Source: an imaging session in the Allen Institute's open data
# A motor cortex neuron waits for the water to come close, while noradrenaline axons follow movement

One neuron in this mouse's motor cortex was wired to a water port, so that its activity pulled the port toward the mouth. For 22 trials it seemed to do the job perfectly, bursting two to three seconds after the start tone. Then the port was made slower. The neuron did not fire on schedule, and it did not fire sooner to make up the loss. It waited until the port had crept close, and burst then.

A third of its neighbours waited too. The noradrenaline axons running between them answered the mouse's movements wherever the port stood. The neuron that was meant to drive the port seems largely to have been driven by it. Together with a slowly fading sensor, this helps explain the mouse's failure at the end.

## The circuit and the experiment

Layer 2/3 of motor cortex is a recurrent network that combines sensory input with the preparation of movement. It receives noradrenaline from the locus coeruleus, a small brainstem nucleus. Other work shows that these axons follow arousal and movement, with much of their activity shared across the cortex (Collins et al., 2023, eLife). They also signal mismatches between expected and actual sensory input and can promote plasticity (Jordan and Keller, 2023, eLife). They are therefore a candidate for telling cortex when to learn.

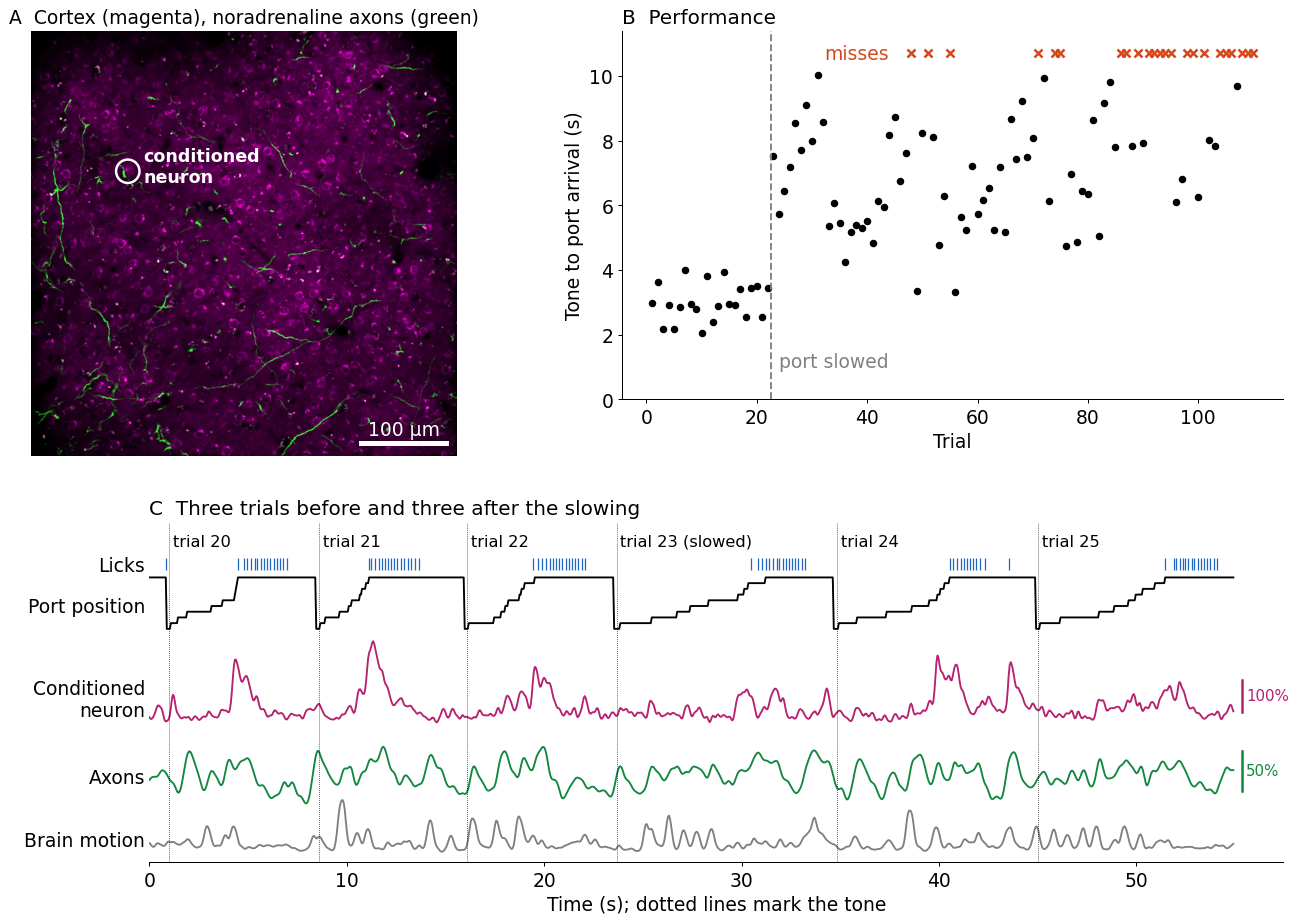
Cortex and axons were imaged together for about 20 minutes in a water-restricted, six-month-old female mouse. The field was half a millimetre wide and 197 µm deep in primary motor cortex (panel A). A red calcium sensor, jRGECO1a, reported 154 cortical neurons, presumably mostly excitatory, in a sample that favours active cells. A green one, jGCaMP8s, was targeted to noradrenaline axons. Single axons were not traced, so their signal is pooled. Percentages for a neuron are brightening above its resting level. For the axons they are relative to their running average.

Each trial began with the port withdrawing and a tone sounding. Whenever the chosen cell, the "conditioned neuron", was brighter than a fixed threshold, the port stepped forward, and the brighter the cell the faster it came. If the port made nine steps, about 6 mm, within ten seconds, a lick released water. Mice typically learn this task within tens of trials by raising the chosen cell's activity fairly selectively (Daie et al., 2026, bioRxiv preprint).

At trial 23 the brightness above threshold needed for a given speed was raised 2.8-fold. The mouse won all 22 fast trials, 57 of the next 63, and only 8 of the last 25 (panel B). No video was available, so small shifts of the brain stand in for body movement. How much training the mouse had already had is unknown.

## 1. The conditioned neuron fires when the port is near

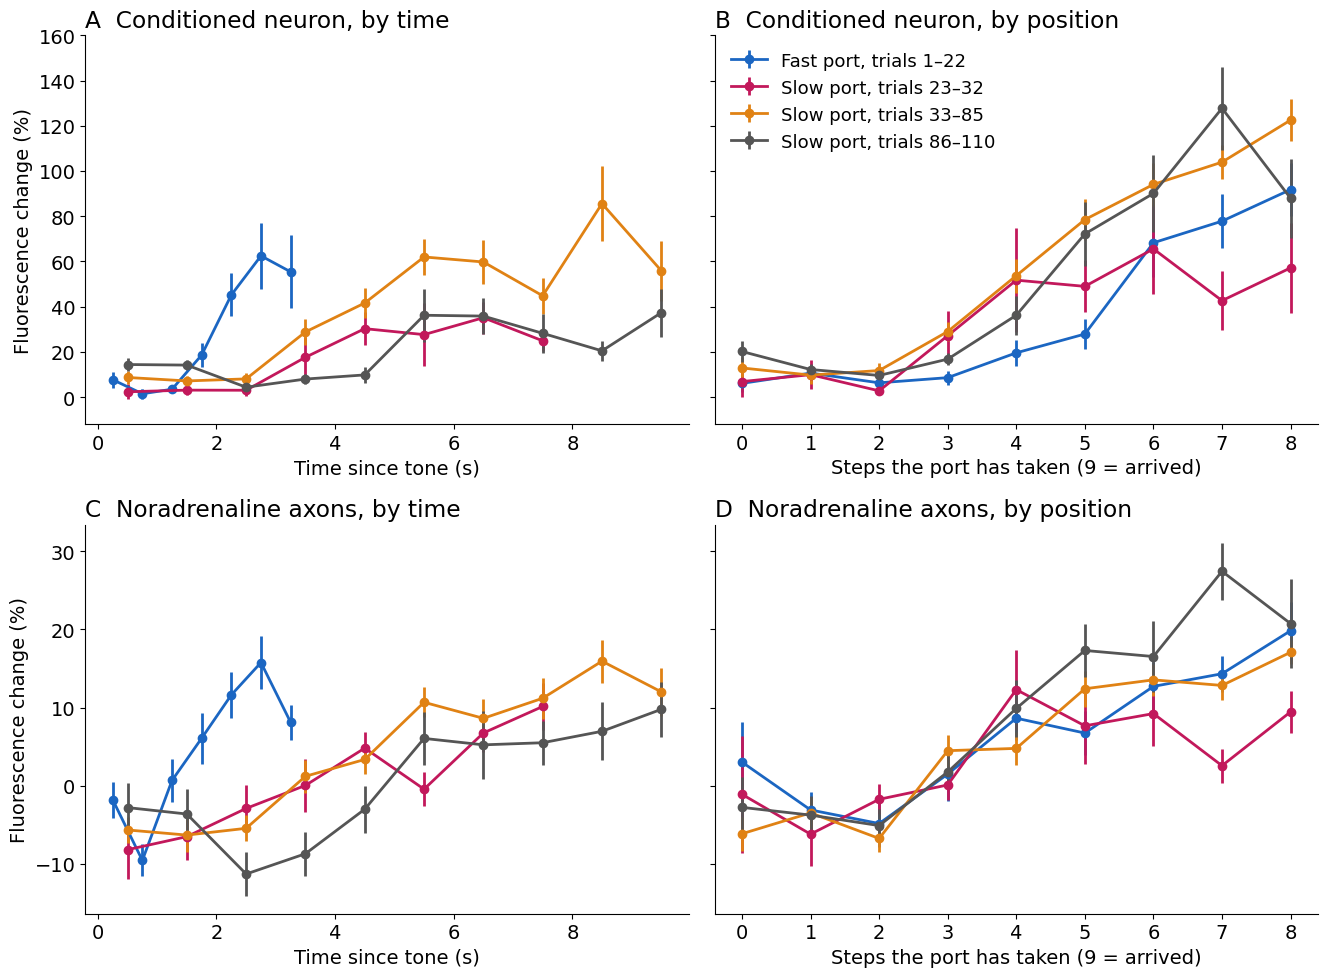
In the last ten fast trials, the conditioned neuron averaged 60% above rest between 2 and 3.5 seconds after the tone. In the first ten slow trials it averaged 7% in the same window. On the very first slow trial it was already down to 5%, so the delay did not have to be learned. The burst now came seconds later, and median travel time jumped from 2.9 to 7.8 seconds. The curves above (means and standard errors) start to rise seconds apart when plotted against time, but all at the third or fourth step when plotted against position.

The neuron began about 2 large bursts per minute while the port had taken two steps or fewer. It began 15 per minute at steps three and four, and 40 per minute from step five on. These rates were similar with the fast and the slow port. Nor did waiting release it: more than five seconds into a trial, it still almost never burst before the third step.

A cell that moves the port is bound to be active when the port has advanced, so some of this could be circular. But these positions were taken before each burst began. Bursts were about 12 times more frequent from step three on than before it. When the cell's own activity was shifted in time and used to drive a simulated port, the ratio was typically below 2 and never reached 10 in 200 tries.

The likely mechanism is positive feedback through the animal. The port comes near, the mouse senses it and moves, the neuron fires, and the port comes nearer. In the published version of the task the whiskers report the port's position. Here, 85% of the neuron's bursts coincided with a detectable movement, against about 60% by chance at the same port positions. Movement was not the whole cause, though. A movement raised the cell about three times as much with the port near as with it far, and the size of the movements did not explain the gap.

## 2. The surrounding network also follows distance

The conditioned neuron was one of many. Of the 154 cells, 50 were more active with the port near and 32 with it far. Among the 41 other cells whose activity could be predicted on held-out trials from either position or elapsed time, position was the better predictor for 35.

The relation survived the change of speed. A readout of port position, built from the other cells on fast trials alone, still tracked the port on slow trials (correlation 0.59). With position accounted for, it carried essentially nothing about elapsed time (−0.06).

The conditioned neuron's partners were scattered. Fourteen cells correlated with it above 0.3, at distances from 56 to 417 µm, and correlation did not fall appreciably with distance. That suggests a widespread ensemble with common input, and argues against light spilling between neighbours. The input could be touch from the approaching port or the posture the mouse adopts in response. This session cannot separate the two.

The tone and withdrawal of the port excited only 15 cells. Twelve others were active but not reliably linked to position, movement or reward.

## 3. Resting glow started each trial, and its fading weakened the loop

If the neuron waits for the port, something else must bring the port the first few steps. That was mostly the sensor's resting fluorescence and its noise. Early on, the cell's brightness between bursts was above threshold 58% of the time, so the port crept forward with no burst at all. In a simulation that reproduced 106 of the 110 real outcomes, this between-burst signal alone won every fast trial, in about five seconds. Perfect early performance was thus no evidence of skill.

Over the session the cell's resting brightness fell by 19%. The median cell in the field dimmed by 18%, which points to bleaching or another optical drift. The threshold stayed fixed, and by the last 25 trials the resting signal crossed it only 17% of the time. The port's third step, roughly where the neuron starts to respond, came 1.0 seconds after the tone on fast trials, 3.0 seconds on trials 23 to 85, and 4.7 seconds thereafter. When the dimming was undone in the simulation, 15 of the 23 misses became hits, compared with 3 when it was left in.

Waning effort may have contributed. The mouse moved about a tenth less during the last 25 trials, mainly because it was very still in one run of five misses. Yet whenever the port did arrive, it licked as before: 10 to 18 licks in three seconds, against a median of 13 at the start. Much of what looks like giving up was probably a loop that no longer got started.

## 4. The neuron came to do more near the port, but not to start early

The conditioned neuron's activity in the last second before the port arrived was 50% on fast trials and only 41% on the first ten slow ones. It then rose to 99% on the successful trials from 33 to 85, with no further change to the port (p < 0.001; second figure, panel B). Just before reward, its increase was the largest of all 154 cells. Travel time also recovered, from 7.8 seconds on trials 23 to 32 to 5.4 seconds on the next eleven, before lengthening again.

A slow port tends to finish its trip during a large burst, which can inflate that measure. Unchanged activity from the fast trials, replayed through the slow port, gave about 50 to 90%, depending on the model. But the rise also showed over the whole approach from step three on, misses included: 29% on trials 23 to 32 and 56% on trials 33 to 85. Part of it was recovery, since the cell's overall mean went from 27% on fast trials to 20% and then 30%. Its peak per trial did not grow reliably.

This resembles the late-trial increase that marks learning in the published task, though here it could also be renewed effort. What did not occur is the change that would have solved the task, namely frequent bursting while the port was still far away.

## 5. Noradrenaline axons follow movement and ignore the tone

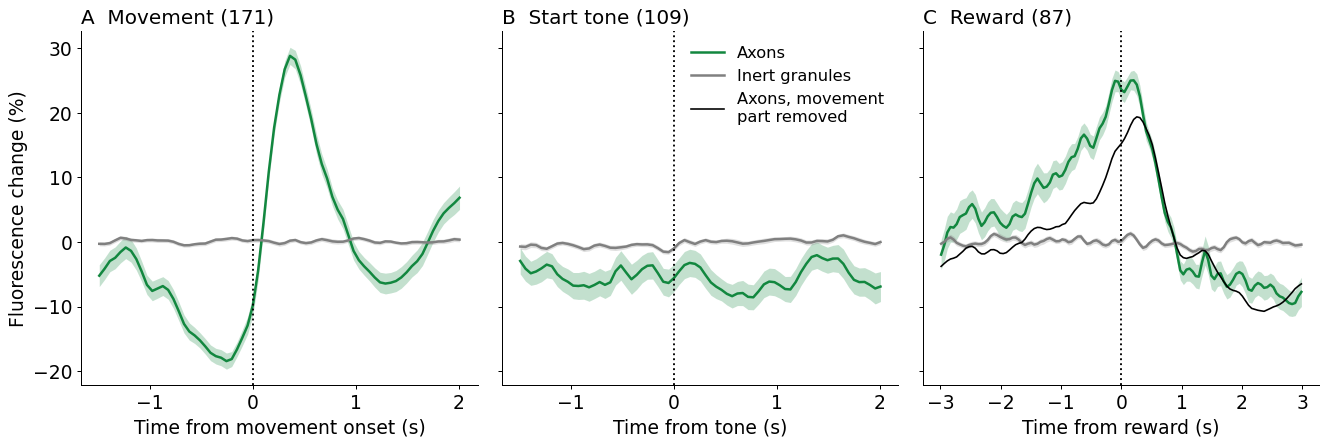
The axons were seldom steady. They rose and fell every second or two, and movement was the best predictor of when. Across 171 movements made away from licking, they climbed 42 percentage points from the preceding stillness and peaked 0.36 seconds after onset (panel A). They rose on 98% of these occasions. Brain motion predicted 47% of their variance on held-out trials.

Thin axons can brighten simply by shifting into focus, but that is unlikely to be the cause here. The shifts were 1 to 1.5 µm, and the axons lagged them by 0.2 seconds. Axons brightened in all five parts of the field examined, and for shifts in either direction. Inert fluorescent granules in the same images changed by less than 1% on average. Leakage from the red sensor was far too small to matter.

The five groups of axons rose and fell together, with correlations of 0.41 to 0.75. Some may be branches of the same few neurons. Either way, this patch of cortex received a largely common signal. Unlike the conditioned neuron, the axons answered a movement about equally whether the port was far or near (40 and 44 points).

The start of a trial, with its tone and retreating port, changed the axons by −0.2 ± 2.5 points (panel B). That is notable for a system known to respond to salient events. One guess is that the tone was both familiar and of little use to an animal whose real cue was the approaching port.

The axons did climb as the port approached. They were 21 points higher over the last three positions than over the first three, and rose on 96 of the 99 trials that got that far. Like the cortex, they followed position better than time (14% against 6% of variance; see the second figure). But only 9 of the 21 points remained once movement was accounted for. Over half the ramp thus reflects a mouse that stirs more as the water nears. The probable source is drive to the locus coeruleus that accompanies the start of an action, in line with the earlier work on movement.

## 6. The noradrenaline peak at reward does not need the reward

Around reward the axons stood 23% above their average, 29 points higher than early in the trial (panel C above). About 18 points of this survived the removal of sideways brain motion, and may accompany the tongue's reach. The rise began well before the water. It was over 0.9 seconds after delivery, although licking went on for a median of 2.2 seconds. Steady drinking was a quiet time for these axons.

Ten misses provided a natural test. On these trials the port stopped just short, and the mouse reached it with its tongue but got nothing. In the second after the first lick, the axons averaged 21% on these dry trials and 22% on the 40 rewarded trials from the same part of the session. Ten trials cannot exclude a small response to water, but most of the peak belongs to the attempt.

The axons also showed little sign of surprise when the port first slowed. They did not rise at the moment water used to arrive, and their mean level relative to the granules changed by less than 2%. Their reward peak was similar on fast and slow trials (25% and 23%). It was larger after a miss (30% against 23%), but the gap nearly vanished once movement was accounted for. Its size predicted neither the conditioned neuron's next burst nor the speed of the next trial.

This does not contradict the error signals found in other tasks. The slowing unfolded over seconds, and pooling could hide a minority of axons that behave differently.

## 7. Water moves the cortex on to its next state

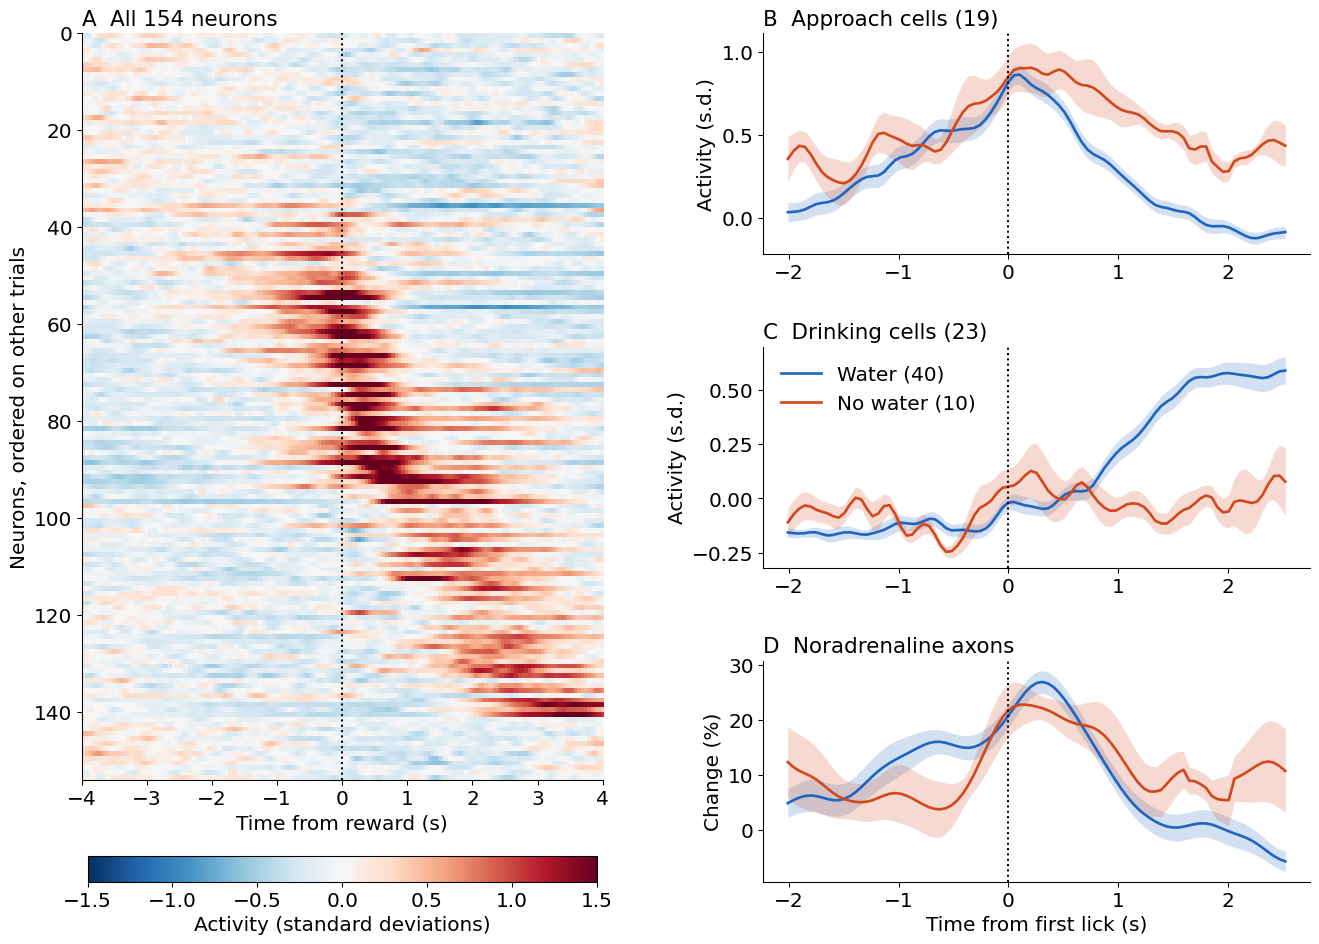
In the seconds around reward, 137 of the 154 neurons (89%) changed their activity reliably, and they did so in sequence (panel A). Twenty-eight peaked in the last 1.5 seconds before water, 37 in the first second after it, and 47 later, during and after drinking. The other 25 were most active earlier, during the wait.

The dry licks show which part of the sequence depends on the outcome. The cell groups in panels B and C were chosen from the first 47 trials and tested on later ones. Nineteen "approach cells" reached about the same peak at the first lick with or without water. So did 29 cells that normally peak just after delivery, which a simple average would have labelled reward cells.

The two outcomes then diverged. Between 1.2 and 2.5 seconds after the first lick, water had returned the approach cells to their average, whereas without it they stayed 0.48 standard deviations above. Twenty-three "drinking cells" did the reverse, reaching 0.51 standard deviations with water and −0.07 without (both contrasts p < 0.0001). The conditioned neuron, whose burst had been smaller on dry trials, also lingered (43% against 17%). So did the axons (12% against 0%; panel D).

The port stayed near the mouth in both cases, so nearness alone does not keep approach cells firing. They may simply accompany reaching. Reaching shifted the brain slightly in depth, and on dry trials that shift persisted, as if the mouse were still straining. The shift itself explained only about a quarter of their lingering signal. The switch to drinking cells might come from taste, or from swallowing and rhythmic licking; licks went unrecorded for most of this window on dry trials. Local inhibition of the approach ensemble is one possible mechanism, but it was not measured.

## 8. A miss carries over into the next trial

Without water, part of the approach state outlasted the trial. Between 0.5 and 1.5 seconds after the next tone, with the port withdrawn, the conditioned neuron averaged 25% after a miss and 6% after a hit. Misses being commoner late did not explain this. The next tone came sooner after a miss, 2 seconds against 3.7, but at equal delays a gap of 11 points remained. Beyond 1.5 seconds the difference was usually only a few points. The other approach cells dropped as the port withdrew yet stayed above their level after hits, while cells that prefer a distant port were held down.

The axons reset sooner. Just before the tone they were 15 points higher after a miss than after a hit, but half a second after it the difference had gone. The lingering cortical activity could be sustained by cortical or thalamic loops, or by a posture the mouse had not yet relaxed. It brought no measurable benefit, since trials after a miss were no faster overall.

## What this suggests

In this one session, motor cortex passed through waiting, approach and drinking, and events at the port appeared to set when it moved from one to the next. The conditioned neuron belonged to the approach ensemble. It was good at finishing the port's journey and rarely began it.

The noradrenaline axons were active whenever the animal began to act, and the conditioned neuron was more closely correlated with them (0.45) than all but one of the other cells. As a guess, such an input could mark recently active synapses as eligible for change, leaving some other signal to say whether the action paid off. If so, it would mainly have marked activity that occurred once the port was already near, which might help explain why the neuron's late activity grew while it never took up firing early. Testing that would require moving the port independently of the neuron and silencing the axons.

